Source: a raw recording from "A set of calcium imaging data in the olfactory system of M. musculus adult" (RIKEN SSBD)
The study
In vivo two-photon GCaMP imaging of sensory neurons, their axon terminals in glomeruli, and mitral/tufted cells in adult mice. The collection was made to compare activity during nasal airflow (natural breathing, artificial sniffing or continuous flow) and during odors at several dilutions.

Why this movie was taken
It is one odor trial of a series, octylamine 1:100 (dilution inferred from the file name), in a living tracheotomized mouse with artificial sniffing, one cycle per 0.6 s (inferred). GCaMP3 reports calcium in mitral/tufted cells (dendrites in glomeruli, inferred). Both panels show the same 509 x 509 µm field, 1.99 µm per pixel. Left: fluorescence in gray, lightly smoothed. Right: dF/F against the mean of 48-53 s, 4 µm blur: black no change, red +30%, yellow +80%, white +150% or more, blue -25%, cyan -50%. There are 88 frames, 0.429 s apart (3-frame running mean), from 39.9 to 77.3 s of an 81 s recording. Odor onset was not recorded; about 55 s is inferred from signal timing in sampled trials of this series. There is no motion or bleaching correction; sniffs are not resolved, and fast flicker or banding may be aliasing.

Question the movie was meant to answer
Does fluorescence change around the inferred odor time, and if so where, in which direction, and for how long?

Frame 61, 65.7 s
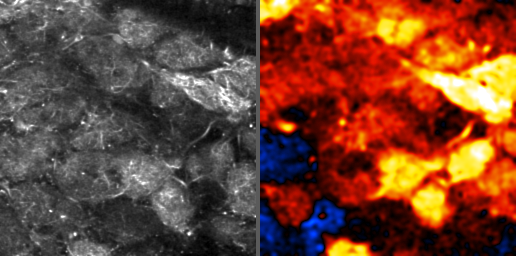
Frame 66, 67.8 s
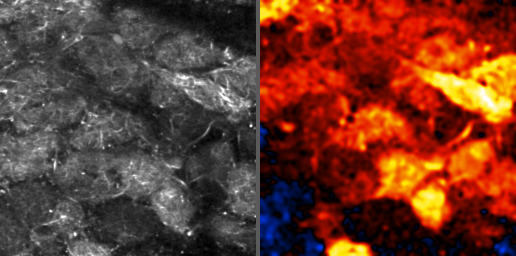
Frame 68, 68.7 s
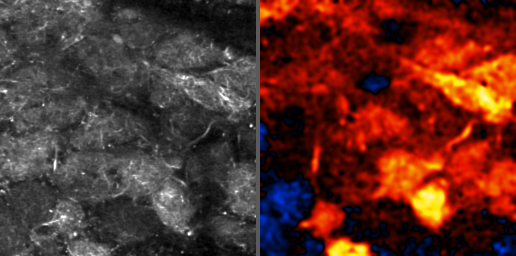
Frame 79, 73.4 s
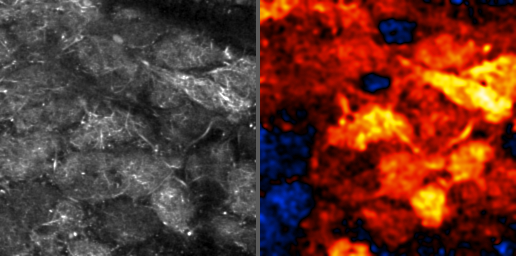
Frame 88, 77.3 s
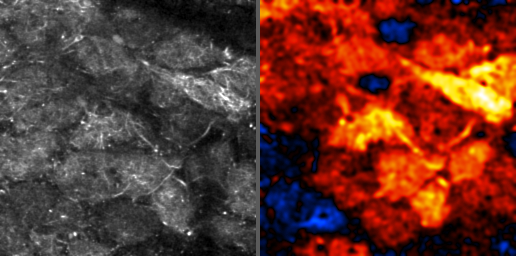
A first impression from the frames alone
The second wave may recruit different dendrites in the central glomerulus from the first wave. Central tufts reach broadly comparable brightness around 56.2 s and after about 71 s. A straight process leaving the glomerulus, ending in a bright bead, stands out only in the second wave (clear from 70.9 s). Fine branches are also more distinct then, and the strongest region is shaped differently. The same glomerulus may therefore be served by different cells in odor-period and later activity, for example tufted and mitral cells or early- and late-firing sister cells. The process runs toward the curved process, which has been bright since 55.4 s, so the two converging dendrites have different histories. Brighter surroundings could have hidden the process in the first wave.

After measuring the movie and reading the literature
One dendrite joins the later glomerular response
In what looks like one cluster of nerve endings in a mouse's smell center, a thin branch stays nearly silent during the first odor-period response in two of three trials but lights up strongly about 20 seconds later in all three, while tufts on the other side of the cluster respond both times.

The tests that would decide this, tracing the process to its soma in a z-stack and sparse labeling, cannot be run here. One animal, one field and one process were seen, in three trials.

A glomerulus gathers input from one receptor type and passes it to a few dozen output cells, the mitral and tufted cells. The first reader suspected that early and late responses of one glomerulus come from different dendrites. The observation holds. In trial 8 the left tufts light up about equally in both waves. A straight process leaving the right side, after flank subtraction, rises about 0.03 in the first wave and 0.15 at 75-77 s, against noise of 0.003; its end bead rises 0.02-0.04 and then 0.33. The flanks brighten equally, so it was not hidden. Drift is at most 0.1 pixel and static beads keep their width. Running means cannot make a difference that lasts over ten seconds.

Trial 9 repeats this. Trial 7 does not: the process is stronger in the first wave than late. So near-silence first holds in 2 of 3 trials, and a fixed odor-versus-later division of cells is ruled out. Relative to left tufts the process is favored late in 3 of 3 trials; relative to right tufts, clearly in 2 of 3.

Does the rest of the glomerulus split too? Right tufts need a share of the bead's time course in all three trials, and far-left tufts hardly any. A second spatial component, with the process removed, repeats across trials and in trials 8 and 9 is larger than in six other regions. Two results weaken this. Twig and bead maps that repeat across trials are matched by random seed pairs. A neighboring region that may hold two glomeruli shows an equally repeatable component, so the split could also mean two abutting glomeruli. The change across the glomerulus is graded, and intermingling was not demonstrated.

I infer dendrites of at least two cells (about 75%), most simply sister cells (about 50%). Two glomeruli, or one cell whose shaft is gated by inhibition, remain possible. Cell type, mechanism and odor offset are untested. The curved process stays bright throughout, and no junction is seen.

The record has no paper text, and the source paper was not found. The nearest paper opened shows different inhalation-linked timing among sister tufted cells of one glomerulus (PMC6597857); slow and off responses in mitral cells are known (PMC4219419). What remains new is a dendrite-level example on a slow time scale: a clear case of a known kind.

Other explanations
1. Two adjacent or overlapping glomeruli, the right one late and trial-variable (about 22%). For: bead-like activity is on the right/upper side; left-right correlation only 0.66 and 0.69 in trials 8 and 9; similar component structure in the elongated region that may hold two units. Against: continuous outline, 0.95 left-right correlation in trial 7, graded rather than sharp change. Not excluded.
2. One cell whose tuft and shaft are uncoupled, the shaft lighting up only when drive or disinhibition is enough (about 18%). For: the shaft is active early in trial 7, where first-wave drive is largest, and in that trial shaft/right tuft is nearly constant (0.73, 0.83). Against: a fixed threshold on mean tuft signal fails; trial 8 early tuft 0.148 gives shaft 0.028, late 0.163 gives 0.152, and trial 7 at 63-66 s tuft 0.124 gives 0.066. Changing inhibition would still fit.
3. Juxtaglomerular interneuron or another labeled neurite (about 5%). Labeling is inferred from metadata only.
4. Focus or motion (about 4%). Against: shifts at most 0.1 px, static bead widths and positions unchanged, repeat in trial 9, early activity in trial 7. A small axial shift selective for this process is not strictly excluded.
5. Masking, saturation or display scaling (about 1%). Against: flank-subtracted traces and equal flanks; at most 0.08% saturated pixels in the region.

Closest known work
Nearest, PMC6597857 (passages opened): imaged cells of one glomerulus and found different inhalation-linked latencies and durations among sister superficial tufted cells. Same: diversity within one glomerulus, two-photon, artificial inhalation. Differs: somata, timing to single inhalations, not a second wave some 20 s later in dendrites. Left as new: a dendrite-level example on a slow time scale, with trial-dependent first-wave recruitment. PMC5890244 (passages opened): awake sister M72 mitral/tufted cells show temporally diverse excitation and inhibition; electrophysiology, first sniff. PMC4219419 (passages opened): mitral cells show slow-rising, persistent and occasional off-responses, external tufted cells fast phasic responses and no off-responses; cites Dhawale 2010 and Kikuta 2013 for differing sisters; does not resolve dendrites in one glomerulus. PMC3610170 (passages opened): apparent offset responses in awake mice could come from sniff bursts. PMC8059884 (passages opened): slow or facilitating glomerular glutamate input that largely matches mitral/tufted calcium. PMC6175855 (passages opened): one glomerulus driven by light, few mitral cells respond. Dhawale 2010 and Kikuta 2013 known only from citations, not opened.

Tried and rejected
Twig/bead map replication as evidence for two arbors: rejected after random seed pairs gave similar values. Masking by bright surround (flank subtraction). Drift and blur (two of the five bead positions never gave a usable fit and were ignored). Single threshold on tuft mean: shaft against tuft has separate early and late branches, though in trial 7 against right tufts the two nearly agree. Uniform gain difference for trial 7: other regions in its first wave were similar or smaller (0.177 against 0.223 and 0.199 at (143,175); 0.337 against 0.335 and 0.298 at (30,200)), but one, at (200,168), was larger (0.276 against 0.172 and 0.119), so a partial condition or state difference between trials remains possible. Sharp border: only a gradient seen. First curved-process boxes missed the structure and were replaced by a mask; trial 7's curved baseline differs (0.162 against 0.105) and was not used. Averaging: the 3-frame running mean (1.3 s) and window means cannot create a difference lasting over 10 s; the slow scan could alias sniff-linked signals, but this would have to affect one process differently for seconds in repeated trials (inference). Single plane, not a projection; the excerpt ends at 77.3 s, so the end of the late wave is not seen.

